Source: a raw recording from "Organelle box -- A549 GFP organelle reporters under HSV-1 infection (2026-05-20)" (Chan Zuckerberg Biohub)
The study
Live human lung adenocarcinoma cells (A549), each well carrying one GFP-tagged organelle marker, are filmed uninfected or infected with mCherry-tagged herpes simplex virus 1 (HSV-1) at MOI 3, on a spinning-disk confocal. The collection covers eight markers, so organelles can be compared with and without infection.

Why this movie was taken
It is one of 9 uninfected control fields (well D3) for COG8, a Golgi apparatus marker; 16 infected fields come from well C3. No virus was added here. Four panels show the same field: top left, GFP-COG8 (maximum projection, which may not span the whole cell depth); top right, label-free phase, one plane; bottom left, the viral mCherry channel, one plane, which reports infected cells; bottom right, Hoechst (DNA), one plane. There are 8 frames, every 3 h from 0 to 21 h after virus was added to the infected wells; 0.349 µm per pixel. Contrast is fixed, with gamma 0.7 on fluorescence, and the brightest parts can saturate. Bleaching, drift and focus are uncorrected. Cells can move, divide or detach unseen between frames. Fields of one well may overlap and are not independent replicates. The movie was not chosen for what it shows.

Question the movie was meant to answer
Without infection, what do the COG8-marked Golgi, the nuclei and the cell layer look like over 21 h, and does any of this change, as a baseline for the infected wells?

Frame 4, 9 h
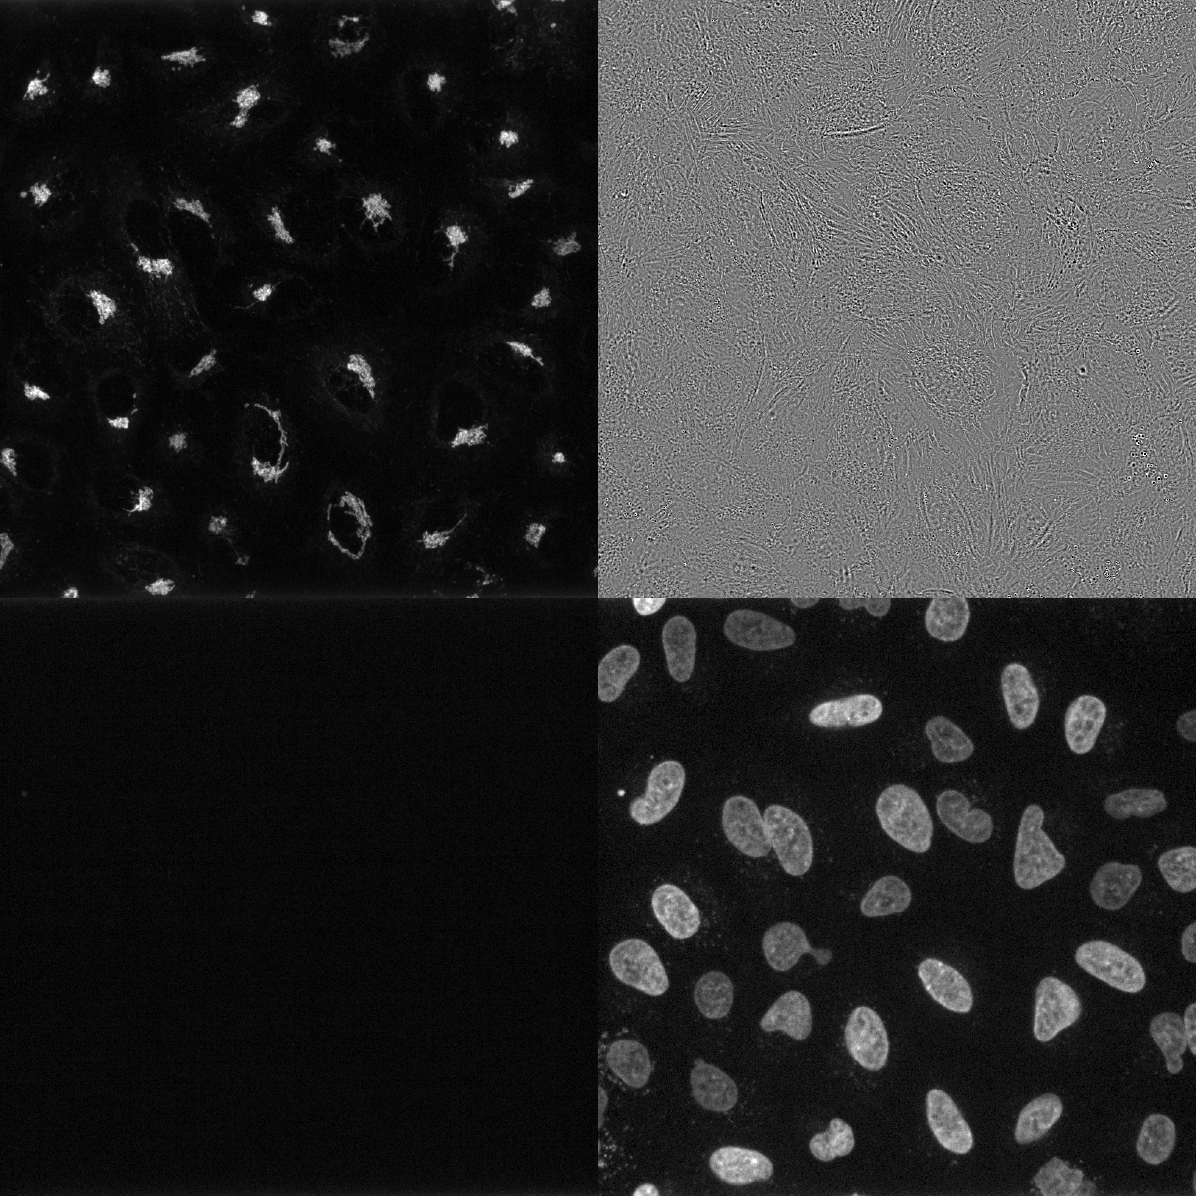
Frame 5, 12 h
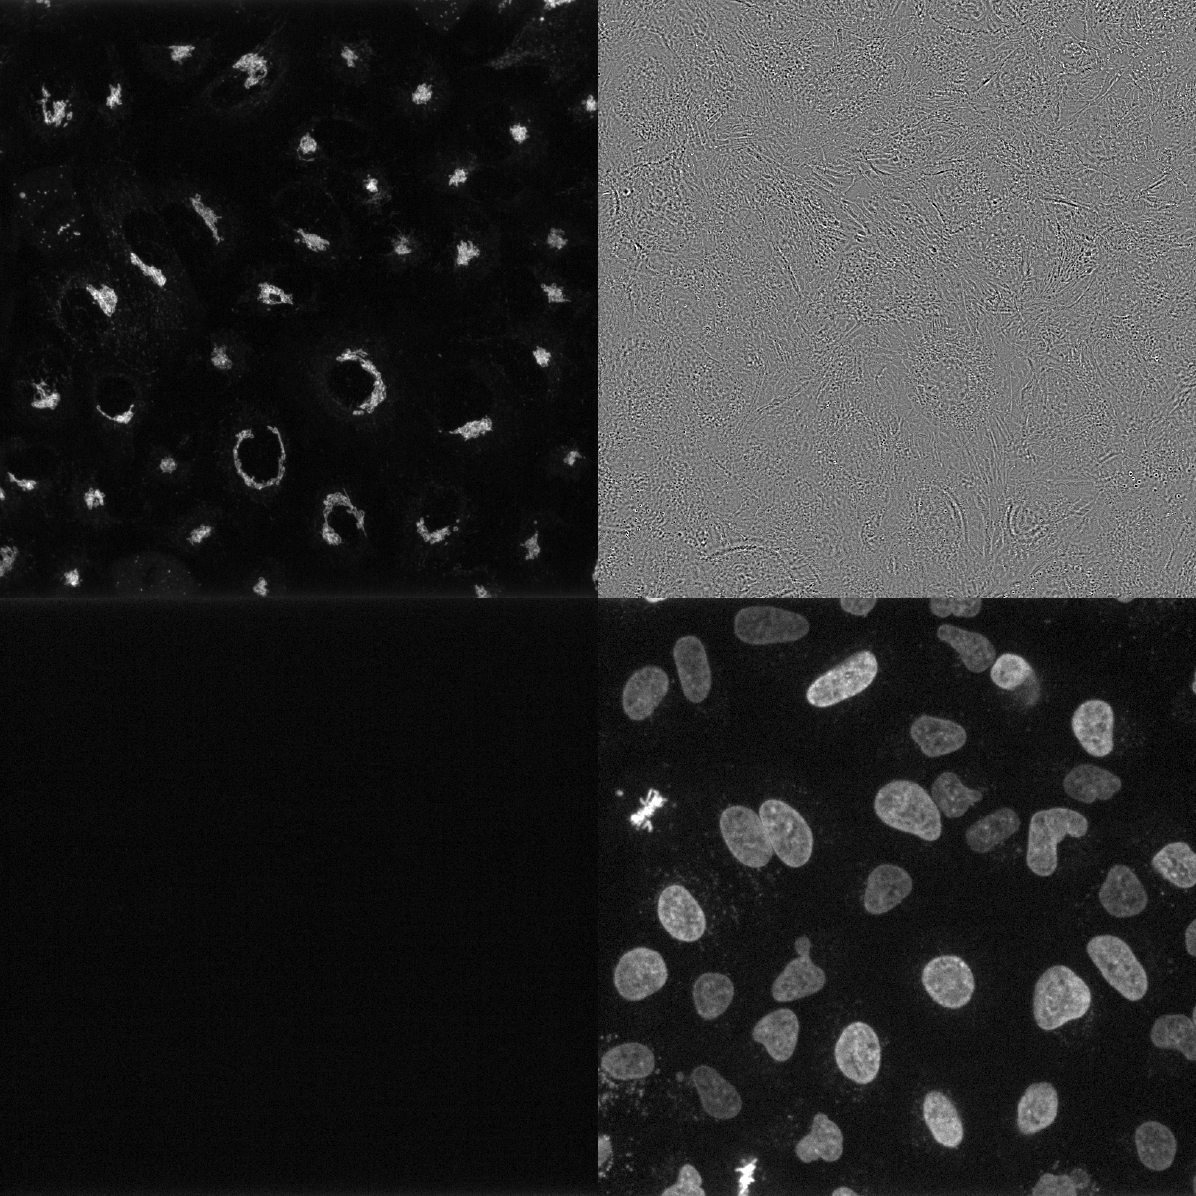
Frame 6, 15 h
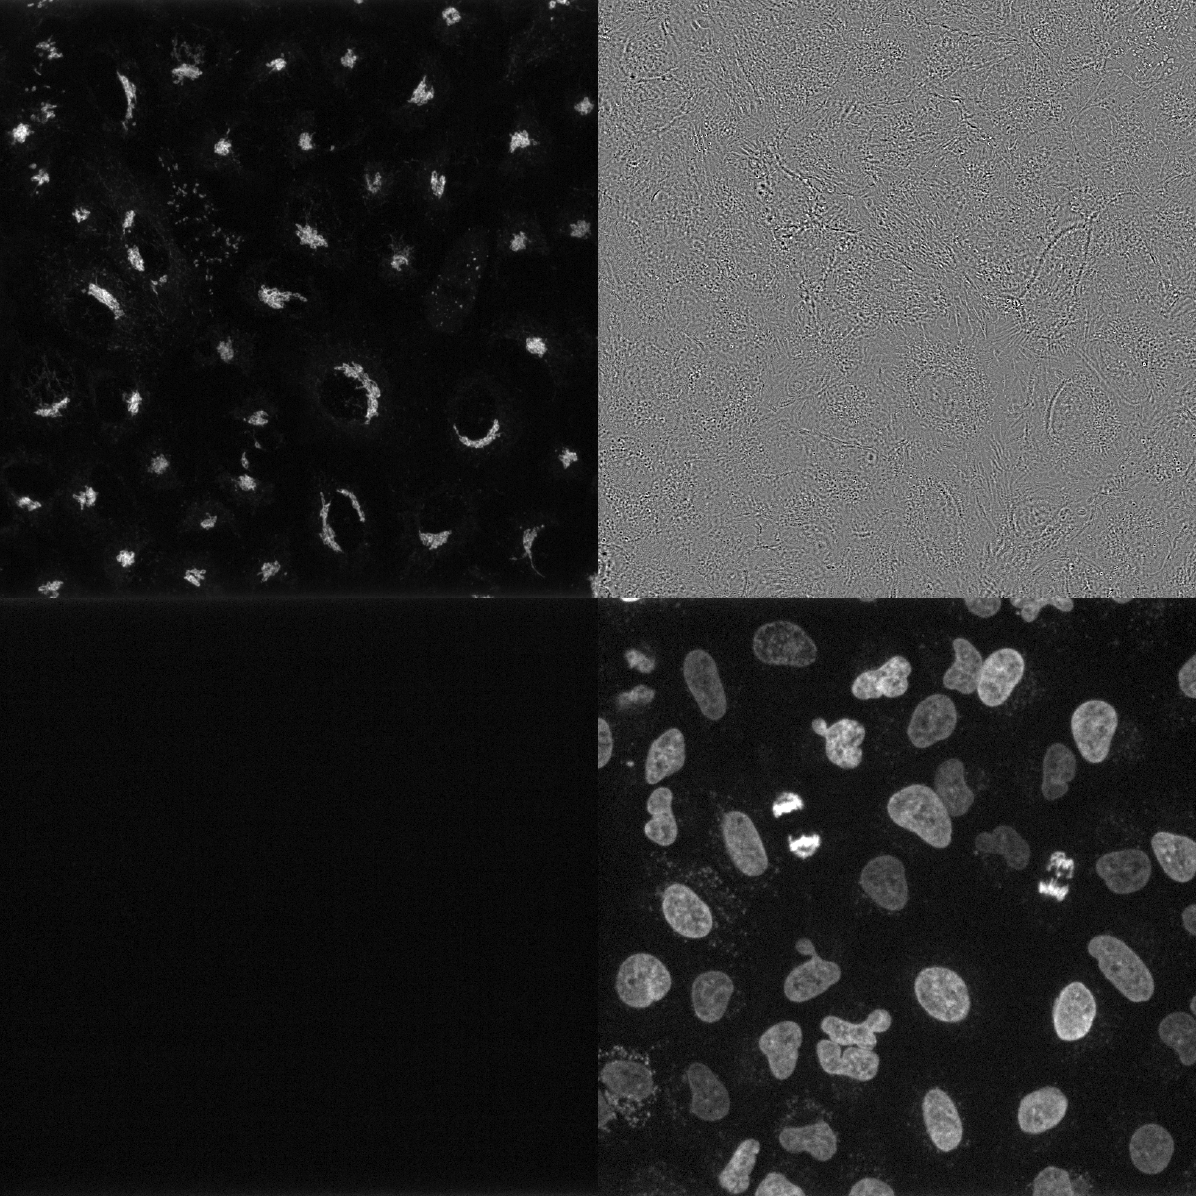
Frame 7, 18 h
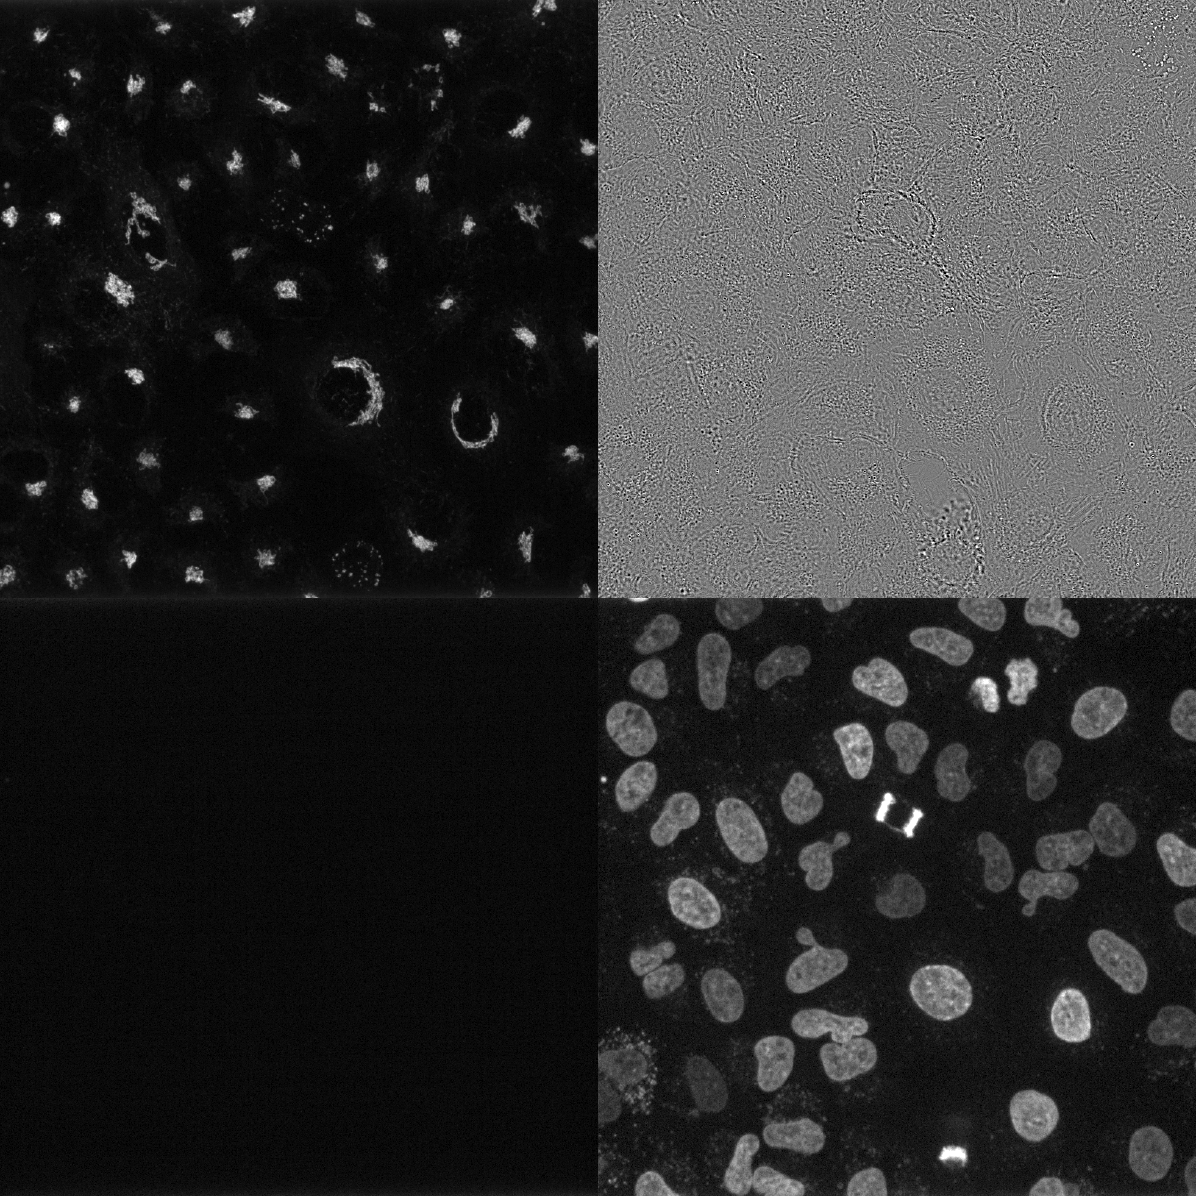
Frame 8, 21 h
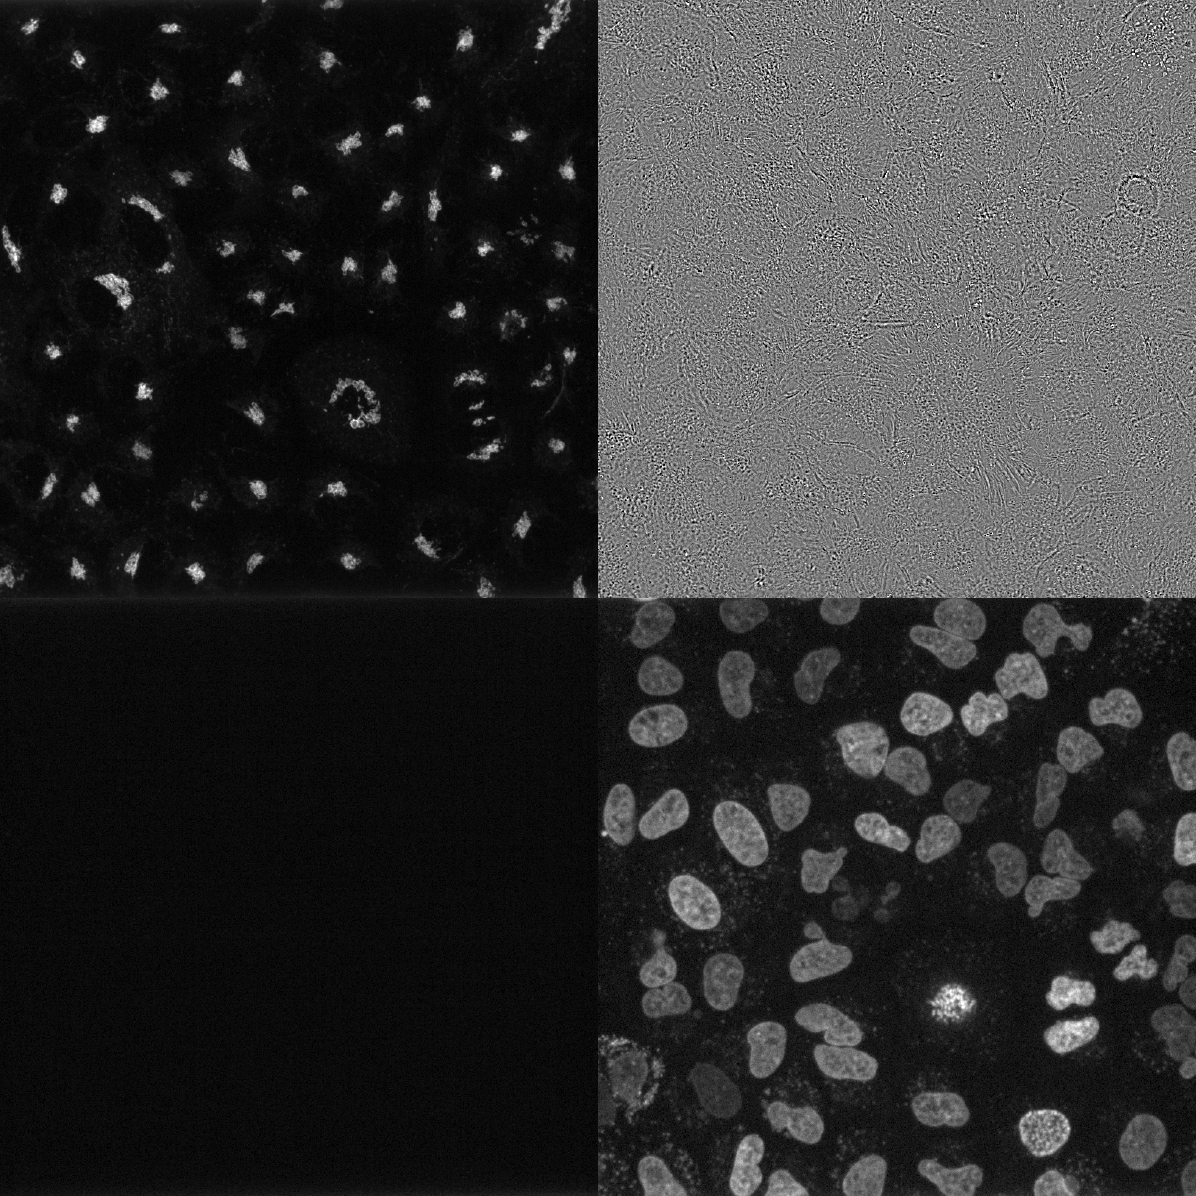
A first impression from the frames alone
The Golgi wraps around the nucleus hours before many divisions. Cells whose COG8 stretched around at least half of the nucleus at 12-18 h were mostly mitotic or replaced by two small nuclei by 21 h (six of seven tallied in the summary). Ribbon unlinking in G2 is known. However, one arc lasted about 12 h before mitosis, longer than a typical G2, so encirclement may begin earlier or simply scale with cell and nuclear growth. The sample is small, one mesh compacted again, and compact-Golgi cells also divided. It matters as a baseline because a pre-mitotic Golgi could be scored as early viral dispersal.

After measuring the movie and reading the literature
Golgi wraps some nuclei, but rarely foretells division
In uninfected lung cells the Golgi of a few cells spreads around the nucleus hours before they divide, much as reported in another human cell line, but only 10 of 54 tracked dividing cells were ever seen strongly wrapped and a few other cells stayed wrapped for most of a day without dividing.

What cannot be tested comes first: these files have no cell-cycle or centrosome marker, one Hoechst plane and a projected GFP channel, so the phase of any wrapped cell is inferred. The test that could be run, whether wrapping predicts division, came out against the reader's broader idea.

The observation is real. In this uninfected field, 6 of 7 cells whose COG8 spanned at least half the nucleus at 12-18 h divided by 21 h, against 9 of 25 others (p=0.033); by outline coverage it is 4 of 5 against 11 of 27 (p=0.16). Cell A goes from 5% to 92% coverage in 12 h and is two daughters at 15 h. D rises from 26% to 74% in its last 6 h. B stays at or above 45% from 0 to 15 h, and the right-of-centre cell C in 5 of 7 frames, before mitosis at 18 and 21 h. Wrapping can therefore precede division by 15 h or more in 2 cells.

It is not a rule. Over three control fields of one well, 10 of 54 dividing cells were ever strongly wrapped, and 37 of 54 were clearly compact in the last interphase frame. Strong coverage was followed by division within 3 h in 6/58 nuclear frames against 48/364, and no threshold rescued this. In the other two tracked fields 0 of 4 cells wrapped by outline at 12-18 h divided. Four cells were wrapped in 7-8 of 8 frames and did not divide in 21 h. Still, within dividing cells coverage is slightly higher in the last interphase frame (p=0.002; two of three fields at p<0.05).

COG8 lying over the face of the nucleus does better as a short-term sign (18/55 against 36/367), but it was chosen after seeing the data, most such frames are not followed by division, the within-cell rise is absent in the main movie (p=0.30), and projection could create it.

The best explanation for A, B, D and probably C is known biology: in RPE1 cells the Golgi extends along the nuclear envelope from S phase and largely encircles the nucleus in G2 (PMC7290758, opened). An S-phase onset makes a lead longer than G2 unsurprising. What differs is that strong wrapping was uncommon here; 3 h sampling could contribute.

The chronic non-dividers are seen but unexplained. For the viral baseline they are a caution: an extended Golgi occurs without virus and without imminent mitosis. In the one infected field inspected by eye, infected cells showed round scattered spots rather than arcs.

Limits: one control well, one curator, 13 of 54 divisions uncertain, repeated frames per cell not independent.

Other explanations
1. Scaling with nuclear size: partly. Coverage-area rho is 0.22; a joint model keeps coverage with an interval of 0.06-0.73 (main only). Without the five chronic cells (a post hoc exclusion), coverage AUC is 0.65 at area >=240 µm2 where area gives 0.51; with them it is 0.56. As sole cause ~10%.
2. A separate non-dividing group with stretched or dispersed Golgi: 5 cells seen, identity untested (arrest, polyploidy, spreading). One (other4_d) has a nuclear outline of ~600-1000 µm2, though its segmentation may include surrounding signal; other2_al is of ordinary size. Does not explain A, B, D. They may simply divide after 21 h.
3. Selection: the tally is right but the field is favourable; 0 of 2 other fields agree. Chance plus selection for the association with division, ~15%.
4. Maximum projection: COG8 above or below a tilted or rounding nucleus gives mesh and inflates angular span, so 'mesh' and G/H could be projection. Rings lying outside the outline, as A at 12 h, are not easily produced this way.
5. Tracking over 3 h gaps: 13 of 54 divisions judged uncertain; dropping them leaves coverage at 6/57 against 35/306, p=1.

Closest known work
PMC7290758 (Cells 2020, opened). RPE1 cells: Golgi compact in G1, extends along the nuclear envelope from S phase with high variance, largely encircles the nucleus in G2, measured as % of nuclear perimeter near Golgi; in prophase perimeter coverage falls as fragments lie above and below the nucleus; brief compaction before envelope breakdown. Same: gradual wrapping beginning many hours before mitosis, and COG8 over the nucleus. Differs: it has centrin, BrdU/FUCCI and 3D; it says compact Golgi is rarely seen in S/G2, whereas here 37 of 54 dividing cells had <30% coverage in the last interphase frame. Left as new: only A549 and COG8, that low frequency, and the chronic non-dividers.
PMC10941482, PMC9263219, PMC6664238, PMC4895030 (not opened, abstracts): Golgi ribbon unlinking or cleavage in G2 is required for mitotic entry.
PMC11853475 (not opened, search text): Golgi of uninfected interphase fibroblast-like cells encircles the nucleus, so encirclement need not be pre-mitotic.
PMC6199859 (not opened, abstract): resting polyploid giant A549 cells after drug; only a lead for the large non-dividers.

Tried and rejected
- Coverage as a 3 h predictor: AUC 0.67, 0.61, 0.62, pooled bootstrap interval 0.56-0.71, but risk difference at the cut -0.11 to 0.08: a weak ranking, no useful threshold. Within 6 h: 8/51 against 88/324, p=0.087 in the opposite direction.
- Mesh as a replacement marker: AUC 0.75, 0.80, 0.73 and stable to threshold (0.73-0.76 pooled), but not risen within cells of the main movie (p=0.30).
- Hoechst texture: AUC 0.34-0.48. DNA content not used: one Hoechst plane with display gamma.
- D_3_0 not counted: overlaps D_3_3 (shift ~203 px, peak 25 SD against 5-8 for other pairs).
- Earlier reading that T and P show the known pre-mitotic compaction: withdrawn. T is compact for its last two frames, at least 3 h, longer than a brief prophase event.
- Virus comparison: by eye in one field, mCherry-positive cells show scattered round COG8 spots rather than continuous arcs; not quantified.

